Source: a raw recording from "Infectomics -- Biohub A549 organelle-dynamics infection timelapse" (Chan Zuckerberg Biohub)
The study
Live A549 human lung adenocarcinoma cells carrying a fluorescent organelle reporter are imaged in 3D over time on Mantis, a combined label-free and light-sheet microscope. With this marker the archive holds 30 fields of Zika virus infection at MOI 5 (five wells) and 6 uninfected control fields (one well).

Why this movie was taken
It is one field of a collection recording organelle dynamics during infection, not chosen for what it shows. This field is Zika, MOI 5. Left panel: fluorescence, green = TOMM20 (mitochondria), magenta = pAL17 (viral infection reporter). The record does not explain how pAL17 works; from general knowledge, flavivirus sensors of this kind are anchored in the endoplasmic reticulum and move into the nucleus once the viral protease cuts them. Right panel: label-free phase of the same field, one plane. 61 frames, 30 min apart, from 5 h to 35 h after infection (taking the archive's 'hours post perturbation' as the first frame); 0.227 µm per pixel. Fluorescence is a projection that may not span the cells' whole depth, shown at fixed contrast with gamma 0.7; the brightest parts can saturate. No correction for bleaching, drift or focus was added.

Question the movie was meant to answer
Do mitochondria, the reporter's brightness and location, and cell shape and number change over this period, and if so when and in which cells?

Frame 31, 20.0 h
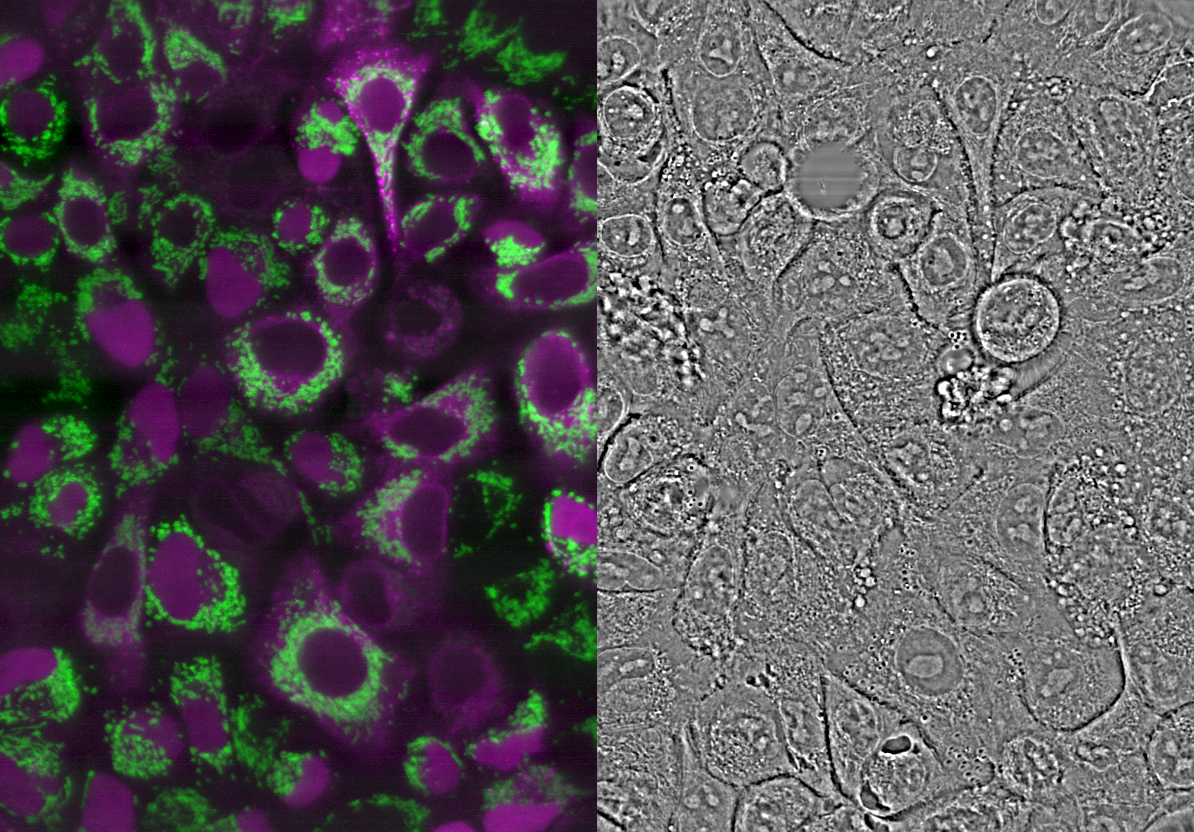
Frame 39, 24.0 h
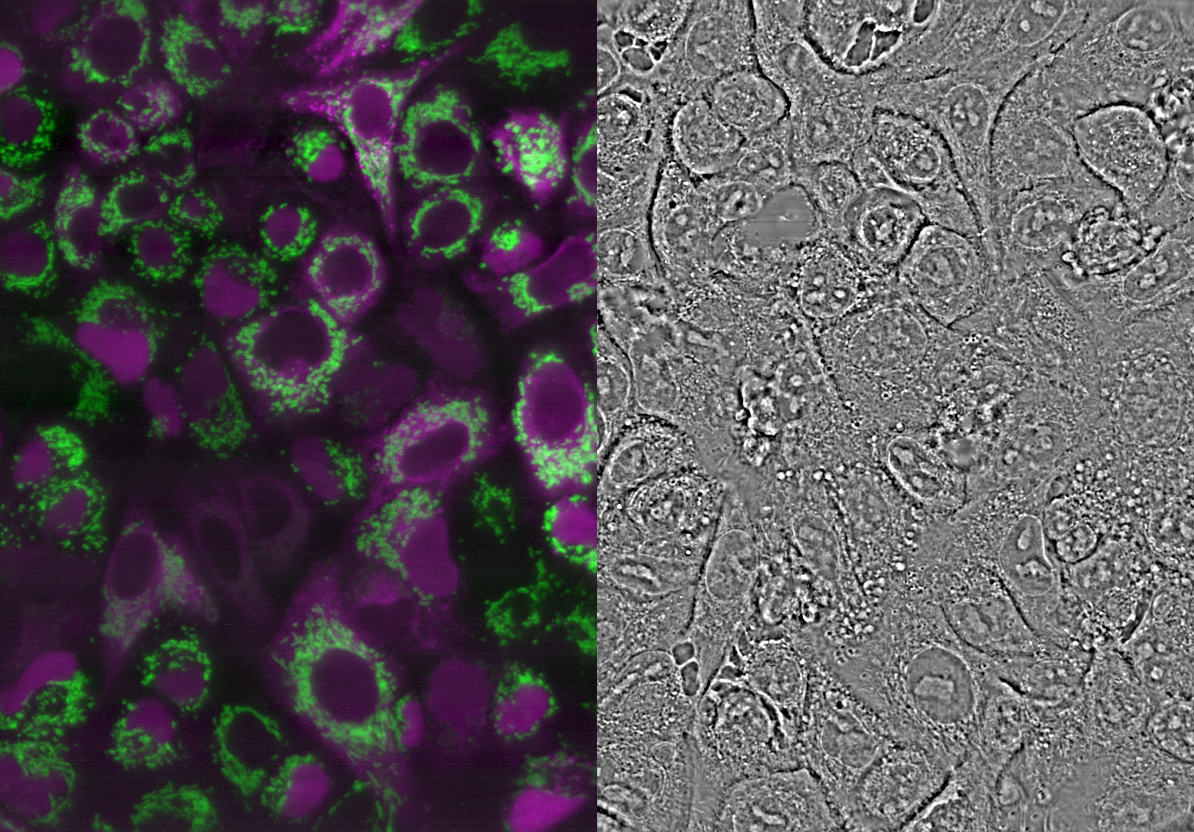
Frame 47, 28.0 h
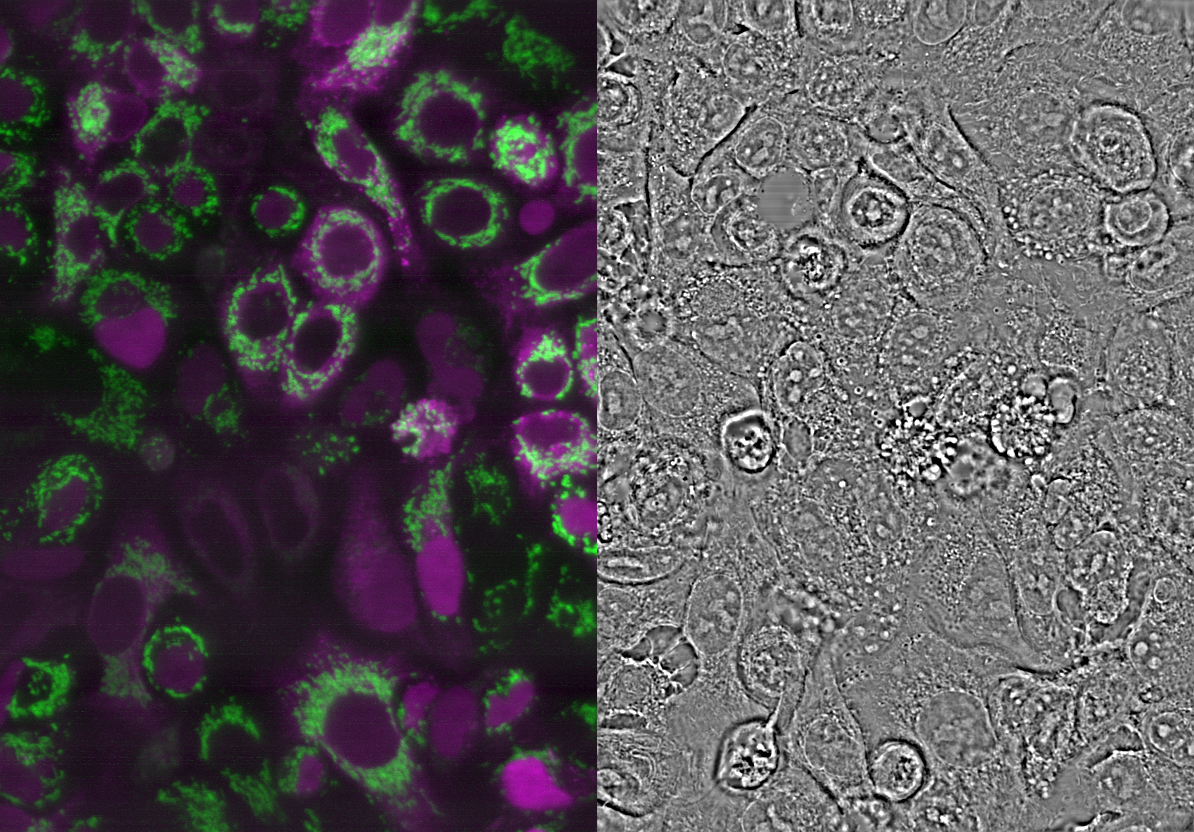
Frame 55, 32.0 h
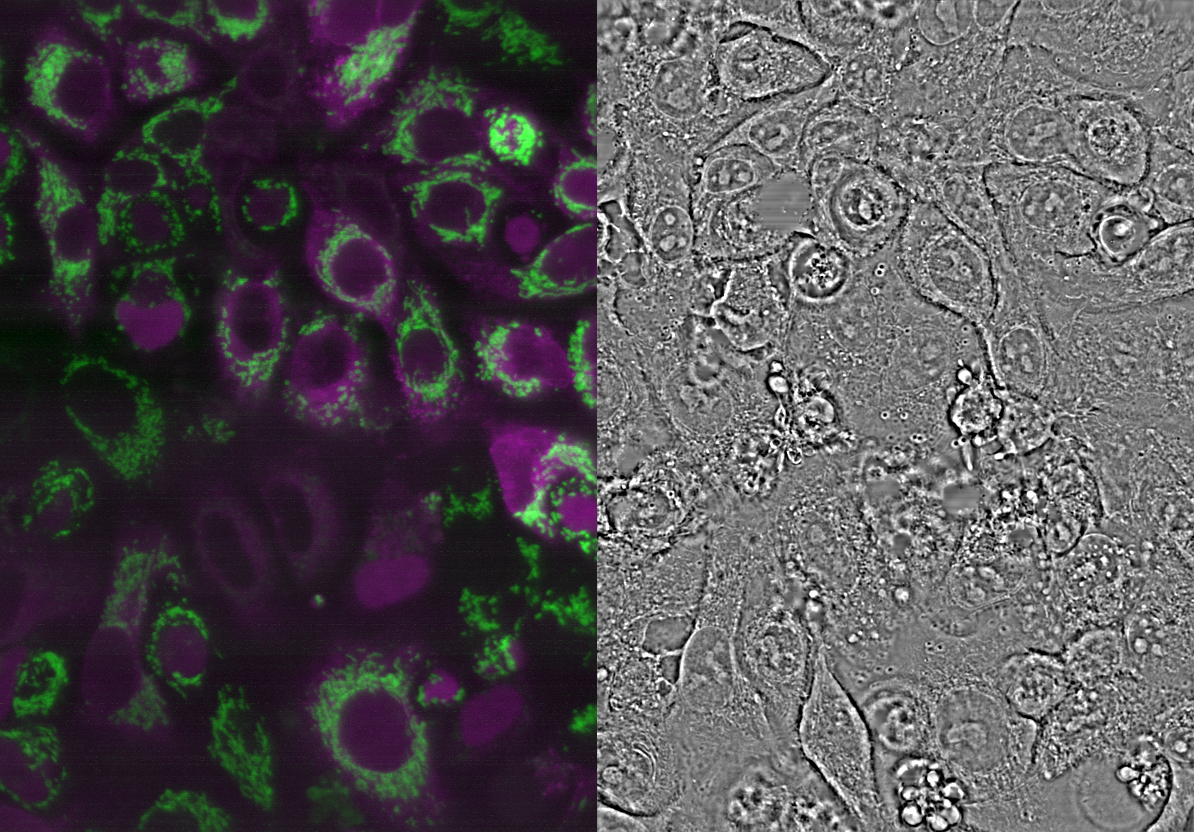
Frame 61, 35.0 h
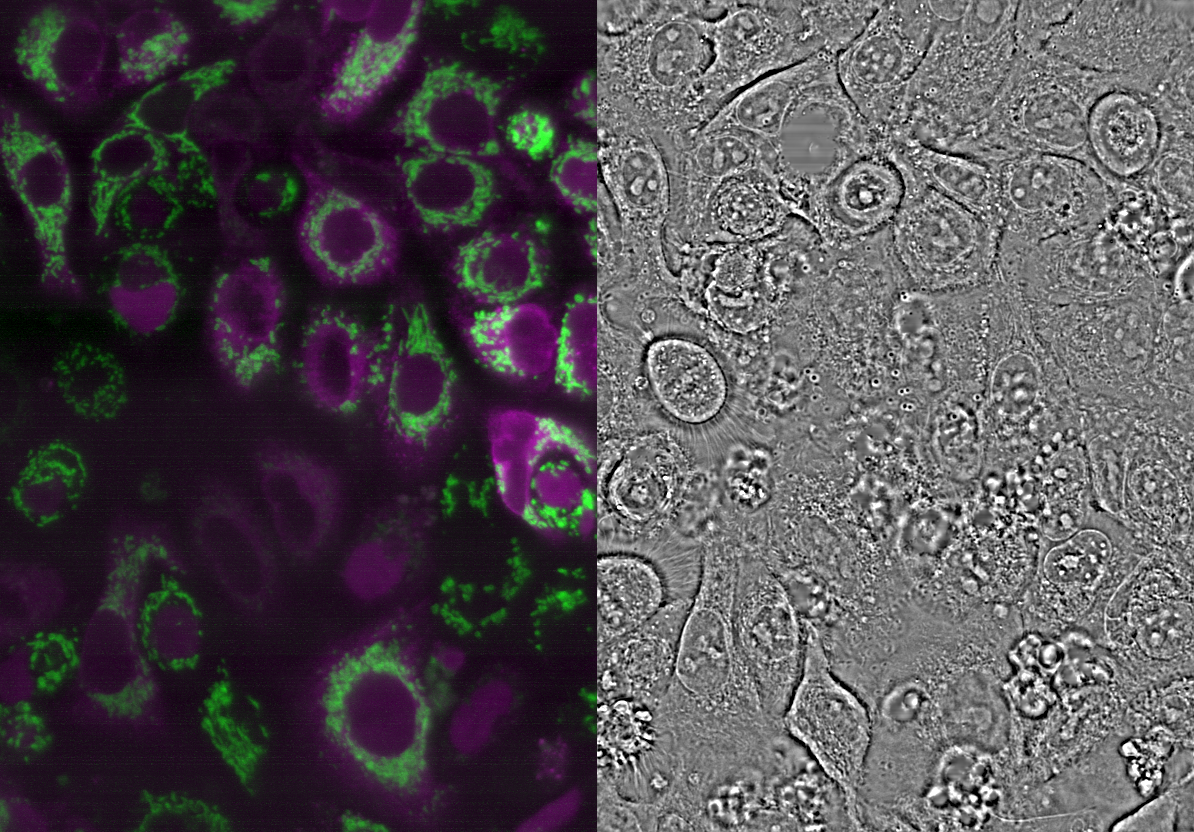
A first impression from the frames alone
A filled nucleus bends into a horseshoe shortly before the cell is lost. Seen in frames: the pAL17-filled area is a smooth oval at 24–26 h, bent at 28–29.5 h, C-shaped around a notch at 30.5 h, and a remnant by 31.5 h amid blebs. Faint TOMM20 lies near the notch. Established: kidney-shaped nuclei indented by viral compartments are described in Zika-infected cells. Inference: here the reporter serves as a nuclear shape marker and suggests progressive indentation over hours before death. The kidney shape noted at 12 h was transient, whereas this one deepens and ends in loss.

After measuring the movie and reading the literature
Infected cell's nucleus curls around a round inclusion
In one Zika-infected lung cell the nucleus bends over about four hours into a horseshoe around a round body in the cytoplasm and the cell then dies; this resembles the bean-shaped nuclei already reported beside Zika viral compartments, and whether the bending has anything to do with the death could not be tested here.

Tests that could not be run come first. Nothing in this movie stains viral RNA, ER or centrosome, no 3D stack is available, and nuclear solidity was not measured in uninfected cells. The automatic test for bending before death failed its own positive control: it did not flag the cell in question. So the cause of the bend and its link to death are untested.

What is seen is clear for one cell. One daughter of the sphere that rounds at 20 h and has divided by 20.5 h has a nucleus that fills with the infection reporter. It is near-oval at 23.5-25 h, pinches into lobes, is an open bean at 28.5 h and a horseshoe from 29 to 30.5 h. The cell contracts at 31 h and is a blebbing remnant at 31.5 h. Solidity falls from about 0.92 to 0.82-0.88, or from 0.87-0.89 to 0.76-0.82 with a tighter outline, while the nucleus comes to enclose about 260 degrees of the notch. The fall is not steady: values recover to 0.90-0.92 at 27-27.5 h in a check, and in the last two hours the arms close but solidity does not drop further.

It is one nucleus, followed continuously. The notch holds a roundish body of intermediate reporter brightness with faint mitochondrial signal. The sister is also arched and is blebbing at 31.5 h, but she was irregular throughout. The mother was already notched. Because the movie is a projection, a notched nucleus turning on its side could produce part of the apparent deepening.

Across three infected fields 10 of 59 filled-nucleus tracks end notched; bean shapes recur in both other infected wells. The one control field has shallow notches and, in the six frames viewed, no horseshoe.

The best explanation, inferred, is a viral compartment pressing on the nucleus. PMC8699624 reports that the nucleus is typically distorted into a bean-like shape beside the Zika viroplasm. Ordinary lobulation around the centrosome remains a fair rival.

On death the counts are inconclusive. Solidity ended below 0.90 in 9 of 48 tracks lost before the last frames and 0 of 11 reaching the end; notched outlines were 9 of 48 and 1 of 11. This leans towards the first reader, but it is weak, and a lost track is not a verified death. Over half of infected A549 cells in a comparable reporter system die within 16 h of translocation (PMC5850402), so an indented nucleus followed by death is expected by coincidence.

The record says nothing on nuclear shape. What remains is a clear live example of a known phenotype; the family history is n = 1.

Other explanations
1. Two overlapping nuclei or a neighbour on top: about 3%. One continuous body is followed from mitosis to collapse and no second nucleus is seen. A separate adjacent pair lower in the field (y about 570) is not this cell.
2. Ordinary A549 nuclear lobulation around the centrosome/Golgi, as in the mother and in some control nuclei: about 25%. Against: no control nucleus seen enclosing a round body so deeply, though only one control field was viewed, by eye.
3. Rotation of an already notched nucleus seen in projection: may account for part of the deepening. At frames 36-41 the puncta lie over the nucleus and later beside it, as a turn would give. Not excluded.
4. Push from a dying neighbour, which blebs beside the nucleus at frames 46-48 as the nucleus kinks: may contribute. Against: the notch faces away from it, and the sister was arched by frame 44.
5. Pre-apoptotic collapse: fits frames 53-54, less well the smooth horseshoe kept for 1.5 h before.

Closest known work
PMC8699624 (opened, passages) is nearest: the Zika viroplasm is toroidal or spherical and the nucleus is typically distorted into a concave bean-like shape adjacent to it at 24 h. Same geometry; differs in that the compartment is stained there, while here one living cell is followed with an infection reporter and the compartment is not stained. Left as new: only the time course in one family of cells.
PMC13517270 (opened): NS3 builds a similar juxtanuclear compartment; no nuclear bean shape in the passages returned.
PMC5850402 (opened): ZIKV protease reporter in live A549; over half die within 16 h after nuclear translocation; no nuclear shape in the passages returned.
PMC9640912 (opened): ER-anchored flavivirus reporter moving to the nucleus; no shape analysis in the passages returned.
PMC10754076 (opened; abstract): live imaging of ER clusters converging in perinuclear main replication compartments; no match to my search words.
PMC13288479 (opened; abstract): asymmetric juxtanuclear clustering of replication vesicles in A549; no match to my nuclear shape words.
PMC5340982, recalled as the Zika paper describing kidney-shaped nuclei: not in the open collection, not checked.

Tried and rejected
First looked at the wrong cells: two adjacent filled nuclei near (385-445, 575) and a C-shaped filled nucleus near (445, 695) at frame 52. Two earlier population detectors outlined ER crescents as nuclei; their population values are not used (the a check outlines of the target are). The third detector still has some poor outlines in its montage, drops many deep shapes through its smoothness filter, and missed the target's own fall; its fall counts are rejected as a negative. Outlines at frames 42-44 of a check (neighbour leak) and frame 46 of a check (broken between lobes) rejected. Control nuclei are unfilled: one false track, no solidity measured.

